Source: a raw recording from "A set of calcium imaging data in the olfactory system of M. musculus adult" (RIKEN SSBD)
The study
Two-photon GCaMP imaging in living mice of sensory neurons, their axon terminals in glomeruli, and mitral/tufted cells, comparing activity during nasal airflow and during odors at several dilutions.

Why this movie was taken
It is one trial of an odor series, scanned as a narrow fast strip to follow single sniff cycles; it was not chosen for what it shows. The mouse is tracheotomized, with artificial sniffing (inferred, one cycle per 0.6 s). GCaMP3 (brighter when calcium rises) is in mitral/tufted cells, inferred to be dendrites in glomeruli. Odor: acetophenone 1:100 (inferred from the label) for 12 s; onset about 55 s is inferred, not recorded, so offset would be about 67 s. Both panels show the same 417 x 24 µm strip. Top: gray fluorescence. Bottom: dF/F against the 48-53 s mean: black no change, red +30%, yellow +80%, white +150% or more, blue -25%, cyan -50%. There are 267 frames, 0.105 s apart, each the mean of 3 scans, covering 48.0-75.9 s of an 81 s recording. The dF/F map is blurred (4 µm); motion and bleaching are uncorrected.

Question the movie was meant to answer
Does the calcium signal in this strip change around the odor exposure or with the sniff cycle and, if so, where, when and in which direction?

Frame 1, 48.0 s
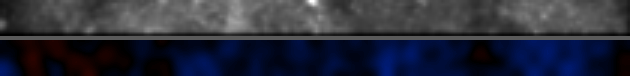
The strip probably crosses the apical dendritic tufts of mitral and tufted cells, the output neurons of the olfactory bulb. Known wiring sends the axons of sensory neurons sharing one odorant receptor into the same glomerulus, where they release glutamate onto these tufts. Synaptic currents and spikes travelling back into the tuft admit calcium, which GCaMP3 reports, while periglomerular and other local interneurons inhibit both the axon terminals and the tufts. Each inhalation can drive this circuit rhythmically, because odor arrives in pulses and because many sensory neurons also respond to airflow itself. Acetophenone, due about 7 s from now, will test which tufts are excited, which are suppressed, and whether their sniff rhythm changes.

For now the tufts are at rest under odor-free airflow. Resting GCaMP3 fluorescence is uneven, with broad brighter patches separated by dimmer gaps, probably neuropil of neighbouring glomeruli; a small bright spot may be a dendrite or cell body. Calcium signal across most of the strip sits slightly below its own pre-odor mean, while a patch near one end sits slightly above. That could be a trough between sniff-driven rises, but noise or tissue motion would look the same in one frame. Following the 0.6 s cycle, about six frames, should help separate them.

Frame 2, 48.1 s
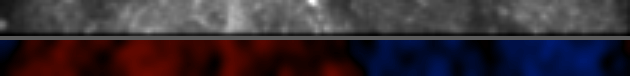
Calcium rises in the dendritic tufts across just over half the strip within about 0.1 s, while the tufts in the remaining part stay below their mean. GCaMP3 there climbs from near or slightly under the pre-odor mean to roughly 10% above it. The patch that was already raised at the end of the strip now belongs to this larger active territory. The split falls near a change in resting brightness, so it probably follows a border between glomeruli or groups of them.

With no odor due yet, the likely drive is airflow: an inhalation excites sensory neurons, and their glutamate depolarizes some tufts before others. In other work, mitral and tufted cells linked to different glomeruli fire at different sniff phases, so the low side may be lagging, or weakly driven by air. A small shift in focus could also brighten one side, although the bright landmarks stay in place; recurrence every 0.6 s would favor sniff drive.

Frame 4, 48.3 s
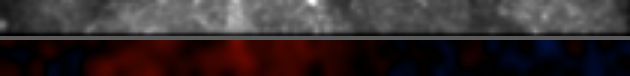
The central and far-end tufts go through one shared calcium pulse rather than a wave. GCaMP3 in both is raised at 48.1 s; the centre peaks about 11% above its mean at 48.2 s and is already easing to about 7%, and the smaller far-end signal, about 7% at its height, is back at its mean. A one-frame difference in a single cycle is too little to say that one glomerular territory leads the other, although the dim gap between them does suggest separate glomeruli.

The tufts on the other side climb only from 5-8% below their mean to about baseline, so they have not yet joined the pulse and may be only weakly driven by air.

An inhalation exciting airflow-sensitive sensory axons would explain such a pulse. The fall is not too quick for this sensor: GCaMP3 decays in about 0.2 s in beating heart cells (PMC4630588). Repetition every 0.6 s in the same tufts would support sniff drive.

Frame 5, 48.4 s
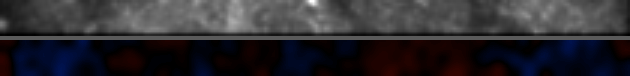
The airflow-type pulse is ending in the centre and at the far end. The central tufts fall from about 11% above their mean at 48.2 s to 7% and then to baseline at 48.4 s, while the far-end tufts dip about 4% below theirs. Calcium entry has probably paused between inhalations while pumps and the sensor recover.

The tufts on the other side hardly take part: those next to the centre sit about 3% above their mean, and those past the next dim gap about 3% below. The late side therefore probably contains at least two glomerular territories, so my earlier note was too broad in treating it as one. A rise of 3% is within ordinary fluctuation and is no evidence that the pulse travels onward.

A fall spread over 0.2 s is compatible with GCaMP3. Because the comparison level is a mean taken across pulses, reaching it does not require the sensor to empty fully. The next test is whether the central and far-end tufts rise together near 48.7-48.8 s.

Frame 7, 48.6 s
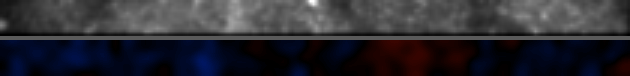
The central and far-end tufts now sit in a shared trough between pulses. GCaMP3 is about 5% below the mean in both at 48.5 s and 2-4% below at 48.6 s. Since that mean averages over airflow pulses, such a trough probably marks calcium clearing before the next inhalation rather than active inhibition.

The tufts between the two dim gaps hold a small, slow rise of their own, from about 3% above their mean at 48.4 s to 4-5% at 48.5-48.6 s, while their neighbours lie lower. Its match to the dim borders suggests a single glomerulus, or a small group. It is too small, and seen only once, to assign to a late phase of the airflow cycle; weak spontaneous input would explain it as well.

Sniff locking is not yet shown, because the next rise of the central and far-end tufts is only just due.

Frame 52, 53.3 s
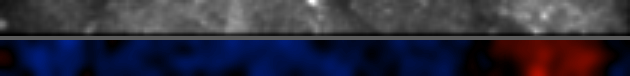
Airflow is now pacing the central tufts. Their GCaMP3 peaks on every cycle from 48.2 to 53.0 s, usually 5-10% above its mean, with troughs up to about 10% below. The latest peak, about 10% at 53.0 s, comes eight 0.6 s cycles after the first. The strip's in-plane movement at this rate is only about 0.02 µm, and the tufts between the gaps show almost no beat, so sniff-timed sensory glutamate is likelier than tissue movement; focus itself was not measured.

The far-end tufts pulse more weakly in the same phase as the centre, on top of slower swings that reach about 14% at 52.4 s and now hold them below their mean.

Beyond the second gap, the tufts gain calcium from 52.8 s and reach about 10-15% above their mean by 53.3 s, while the centre falls. Smaller rises occurred there between 49.6 and 51.3 s without a regular beat. Their restriction to one apparent glomerulus suggests spontaneous activity, since odor is not due until about 55 s; local focus change remains possible.

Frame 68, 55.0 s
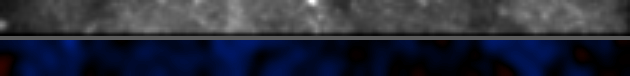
The central tufts go through another brief calcium rise that fits airflow drive. GCaMP3 there sits about 9% below its mean at 54.5 s, climbs from 54.7 s to about 6% above it at 54.8 s, and is below it again by 55.0 s. This peak comes 1.8 s after the one at 53.0 s, or three cycles, and 6.6 s (eleven cycles) after the one at 48.2 s. That strengthens sniff locking, probably through airflow-driven glutamate release onto these tufts. A focus change with the same beat is not excluded, but it would have to spare the tufts between the gaps.

The tufts beyond the second gap have lost their earlier rise: they are near their mean at 54.4 s and slightly below it during the central peak. Their 53.3 s event was therefore transient and has not recurred in this cycle, which favors a spontaneous burst or a local focus change over regular airflow drive.

No odor response is evident at the inferred onset; acetophenone may not yet have reached the epithelium.

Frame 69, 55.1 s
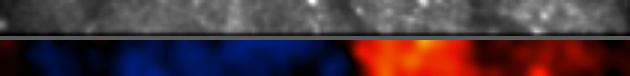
The tufts between the two dim gaps suddenly take in calcium, probably the first sign of acetophenone reaching the nose. Their GCaMP3 goes from near its mean to roughly 40-50% above it within one 0.1 s frame, higher in spots, well beyond the 10-20% swings seen under airflow. The rise fills this patch and stops sharply at the gap facing the centre, supporting my guess that it is one glomerulus or a small group. Sensory axons tuned to the odor probably release glutamate together, driving a synchronous burst in these tufts.

Beyond the second gap, tufts rise more weakly, about 10-20%, with small brighter spots that may be dendrites or cell bodies. The central tufts stay slightly below their mean, much as at 55.0 s, so this is not yet evidence of odor-driven inhibition.

The sharp border and steady landmarks argue against movement, but a spontaneous burst remains possible because odor onset is only inferred. Persistence or repetition at each sniff would favor odor.

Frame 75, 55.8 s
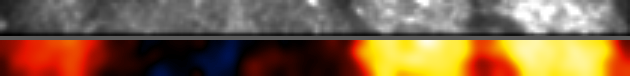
Acetophenone is probably now driving at least three glomerular territories, each with its own timing. Tufts between the gaps lead, reaching roughly 90-100% above their mean by 55.3 s, easing at 55.6-55.7 s and climbing again at 55.8 s, about one sniff after the burst began. That rebound suggests a fresh pulse of sensory glutamate before calcium has cleared; the next cycles will test it.

Tufts beyond the second gap build more slowly, from about 30% at 55.2 s to over 100% by 55.6 s, then hold. My earlier note caught only the start of this response; their separate course and border suggest a second glomerulus, perhaps with weaker or later sensory input, or delayed by local inhibition. The tufts at the far end peak near 55-60% at 55.4-55.6 s and fall to about 35%.

The central tufts rise only 15-20% and return to baseline. Their peak falls one cycle after 54.8 s, so airflow may explain it. Such large, territory-specific rises with steady landmarks make movement an unlikely main cause.

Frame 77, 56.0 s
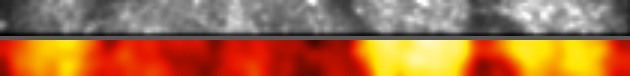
A second odor-laden sniff is probably reaching several glomeruli, now adding calcium to the central tufts too. Their GCaMP3 climbs from baseline at 55.8 s to about 10-15% above its mean at 55.9 s and 25-30% at 56.0 s. This comes one cycle after their last peak but is larger than their airflow swings, so acetophenone may be adding weak excitation. Scattered light from the strong neighbours is an unlikely cause, because their signals are level or falling.

The tufts at the far end rise again, from about 35% to 65-75%, surpassing their first peak; this supports a fresh pulse of sensory glutamate on residual calcium. Tufts between the gaps hold near 100-110%, extending their rebound.

Beyond the second gap, calcium falls from about 110% to 75-85% in 0.2 s, so the plateau I described has ended although odor continues. A fall of this size is within reach of GCaMP3 once calcium entry drops sharply. Reduced glutamate release onto these tufts, or local inhibition of that release, could cause it.

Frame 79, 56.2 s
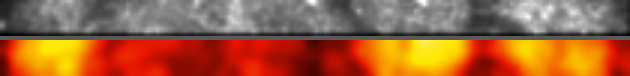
The responding glomeruli are now between pulses of drive, but they are not at the same point in the cycle. Between the gaps, the tufts peaked first, near 55.9 s, and GCaMP3 drops to roughly 70-85% above its mean, with the side facing the centre falling furthest. Beyond the second gap, the decline continues to about 60-70%. The central and far-end tufts peak together one to two frames later, at 56.1 s, near 30% and 75%, and are only beginning to ease, to about 23% and 70%.

The central and far-end tufts therefore share a sniff phase, while those between the gaps lead them; earlier or faster sensory input could explain the lead. This staggering argues against a uniform focus shift. Every responding territory remains above baseline, probably because calcium and the sensor do not recover fully within 0.6 s. A renewed rise between the gaps near 56.4 s would support sniff-pulsed drive.

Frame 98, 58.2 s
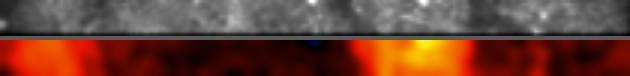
Acetophenone is producing a different time course in each glomerular territory. Beyond the second gap, the tufts have fallen from about 60-70% to within 5-15% of their mean, although odor should still be flowing. Fading of their own sensory input, or local inhibition of it, probably ended this transient response.

Tufts between the gaps follow every sniff, as I predicted, but each pulse is weaker than the last: GCaMP3 peaks near 100% at 56.5 s, 90% at 57.0 s, 70% at 57.7 s and 60% at 58.2 s, with a trough near 33% at 58.0 s. This stepwise decline suggests adapting sensory input or growing inhibition of its glutamate release. The central tufts keep a steadier pulse, from about 6% to 27%, peaking 0.1-0.2 s after those between the gaps, up to about a third of a cycle. The far-end tufts pulse with the centre, most recently from about 43% to 52% and back to 39%. That fixed offset argues against uniform movement and suggests glomerulus-specific timing of input or inhibition.

Because the central tufts return almost to baseline within each cycle, sensor lag alone, which I proposed earlier, cannot explain the sustained elevation elsewhere; continuing drive probably contributes.

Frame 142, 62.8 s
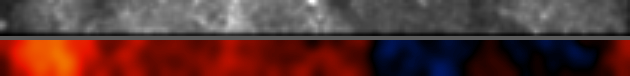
Tufts between the gaps have lost their response although acetophenone should still be flowing. Their sniff pulses shrank step by step, from about 60% at 58.2 s to 37% at 59.4 s, 15% at 60.6 s and 3% at 61.9 s, and GCaMP3 now stays within about 5% of its mean. Sensory adaptation or presynaptic inhibition of the axon terminals are the likelier ends of the drive. In other work, glutamate input and tuft calcium fade together in the same glomeruli (PMC8059884), and habituation after 30 s of odor reflects reduced peripheral input (PMC4585128). Direct inhibition of the tufts is not excluded. Most tufts beyond the second gap are also at or slightly below their mean.

Excitation persists elsewhere. The far-end tufts fall to about 15% at 62.4 s and climb to about 45% by 62.7 s; the central tufts go from near baseline to about 23% together with them, as in most earlier cycles. The central peak falls eight cycles after 57.9 s, supporting sniff locking. Shared tissue movement may add to this synchrony, but it would not spare the silent tufts between the gaps.

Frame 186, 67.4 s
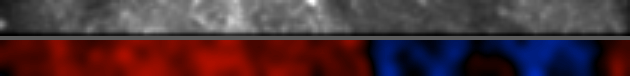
Acetophenone drive to the far-end tufts is probably ending. They still pulse late in the odor period, in step with the centre: GCaMP3 peaks about 42% above its mean at 66.9 s, then falls to about 12% by 67.4 s, below the 15% trough seen at 62.4 s, with only a shoulder near 67.3 s. The central tufts peak near 20% at 66.9 s, bottom out near 5% by 67.1-67.2 s and rebound to about 15%. Through the odor both territories rose together. The missing far-end rise therefore fits odor leaving while airflow still excites the centre, although a small or delayed pulse remains possible. The split also weakens shared movement as the cause of their earlier synchrony.

Tufts between the gaps and beyond the second gap now sit about 7-8% below their mean throughout the cycle, slightly lower and more evenly than at 62.8 s. Loss of resting sensory drive in adapted axons, or sustained local inhibition, could explain this. Suppressed tuft calcium nearly always accompanies reduced glutamate input in other work (PMC8059884), which favors the first. Bleaching is not excluded for a dip this small, though the raised centre argues against a uniform one; recovery later would speak against it.

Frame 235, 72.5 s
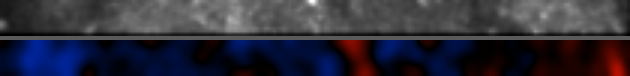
The tufts have lost their odor excitation and returned to weak airflow drive. The far-end tufts, which pulsed to about 42% at 66.9 s, reached baseline near 67.7 s and now stay roughly 7-12% below their mean, pulsing by only about 5% with the centre, which supports my reading that acetophenone had left. Adapted sensory input would lower both their level and their airflow pulse; lingering inhibition is possible, while bleaching or drift would not readily shrink the pulse.

The central tufts keep the beat: GCaMP3 climbs from about 4% below its mean to 9% above it at 72.3 s, nine cycles after 66.9 s, and is below it again by 72.6 s. This matches their pre-odor swing, so the larger pulses during odor probably included added excitation.

Between the gaps, tufts are slowly recovering, from about 8% below their mean near 68-70 s to 4% below, about 5 s after inferred offset. Tufts beyond the second gap rise from about 8% below their mean to slightly above it as the centre falls, resembling their irregular rises before odor more than a sniff response. Narrow borders stay raised without pulsing; sideways drift of under 0.1 µm is too small to explain them, but a focus change is not excluded.

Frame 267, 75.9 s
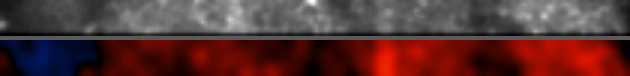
The tufts around and beyond the second gap have regained calcium late after the odor, while airflow keeps pacing the centre. Between the gaps, GCaMP3 has gone from about 4% below its mean to roughly 10-20% above it, with little sniff modulation. Bleaching cannot reverse, so this recovery weakens it as the cause of the earlier dip. Release from lingering inhibition, recovered sensory input or spontaneous activity could each raise calcium about 9 s after the inferred offset. The same tufts rise at this time in repeat trials, which makes slow focus drift or a chance burst less likely.

The central tufts fall below their mean at 75.5-75.6 s and regain about 10% by 75.8 s, six cycles after 72.3 s, as under airflow before odor. Beyond the second gap, tufts fluctuate from about 11% to 22%, but their peaks do not keep a fixed relation to the centre: they are high at 74.9 s while the centre is near its trough. This looks like renewed irregular activity rather than sniff drive. The far-end tufts stay about 6-10% low with hardly any pulse, so recovery after acetophenone differs between territories.

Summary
Sensory axons probably excite the mitral and tufted cell tufts in each glomerulus, while local inhibition shapes their calcium signal. Before odor (48.0-55.0 s), the central tufts pulse on every 0.6 s cycle, usually peaking 5-10% above their mean, as airflow drive would predict; the far-end tufts pulse more weakly in the same phase. Tufts between the two dim gaps barely pulse, and those beyond the second gap show irregular rises to 10-15%. At 55.1 s, tufts between the gaps rise about 40% within one frame, probably as acetophenone arrives, and reach about 110% at 55.9 s. Their sniff pulses then shrink step by step and are gone by about 61.9 s. Those beyond the second gap build to over 100% by 55.6 s but have nearly recovered by 58.2 s. The far-end tufts, on the other side of the centre, last longest, pulsing from about 55.2 to 67.5 s and then staying 6-12% low. The central tufts pulse somewhat more strongly during odor. By 75.9 s, tufts around and beyond the second gap are raised again, while the far end stays low.

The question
Yes for the odor. Calcium rises at the far end, between the gaps and beyond the second gap, with sharp borders and a different time course in each. The far-end response lasts about 12 s, matching the expected exposure. Three repeat trials show the same order, onset (55.1-55.6 s) and durations. Decreases are small: about 7-8% between and beyond the gaps at 67.4 s, and about 10% at the far end afterward. The dips between the gaps and at the far end recur in every repeat, so one-off drift is unlikely; adapted input, inhibition or some bleaching remain possible.

Yes for the sniff cycle, in places. The central pulse keeps a period of 0.601 s before, during and after odor. The far end shares its phase. Between the gaps, sniff pulses are strong only while odor drives that territory. In-plane movement at the sniff rate is only about 0.02 µm and silent neighbours do not beat, so movement is an unlikely cause, although focus was not measured and no airflow trace or blank trial exists.

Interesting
1. The strongest responses fade first, while the weaker far-end response lasts through the odor, in all four trials. In other work, raising concentration turns steady sniff-by-sniff glutamate input into adapting input in many glomeruli, and tuft calcium follows that input (PMC8059884). Receptors with high sensitivity to acetophenone may therefore adapt faster, but stronger presynaptic inhibition would look the same. Imaging sensory terminals and tufts in the same glomeruli across dilutions, with and without GABA-B block, would separate these.

2. Tufts between the gaps peak about 0.18 s, or 0.3 cycle, before the central and far-end tufts during early odor (56-60 s), with the same lead in every trial. Glomeruli therefore keep distinct sniff phases. I am confident of the timing, less of its origin. A recorded airflow trace, altered sniff rates and stopped nasal airflow would test this.

3. After odor (69-76 s), the far-end airflow pulse is about a third to a half of its pre-odor size in all four trials, while the central pulse is nearly unchanged. Adaptation confined to the odor-driven sensory axons would explain this better than drift.

4. Tufts between the gaps recover from below their mean to 5-12% above it on average by 74.5-76 s in every trial, so this is probably a delayed rebound or an unrecorded event in the protocol; the rise beyond the second gap varies between trials. Longer trials and odor-free controls would help.

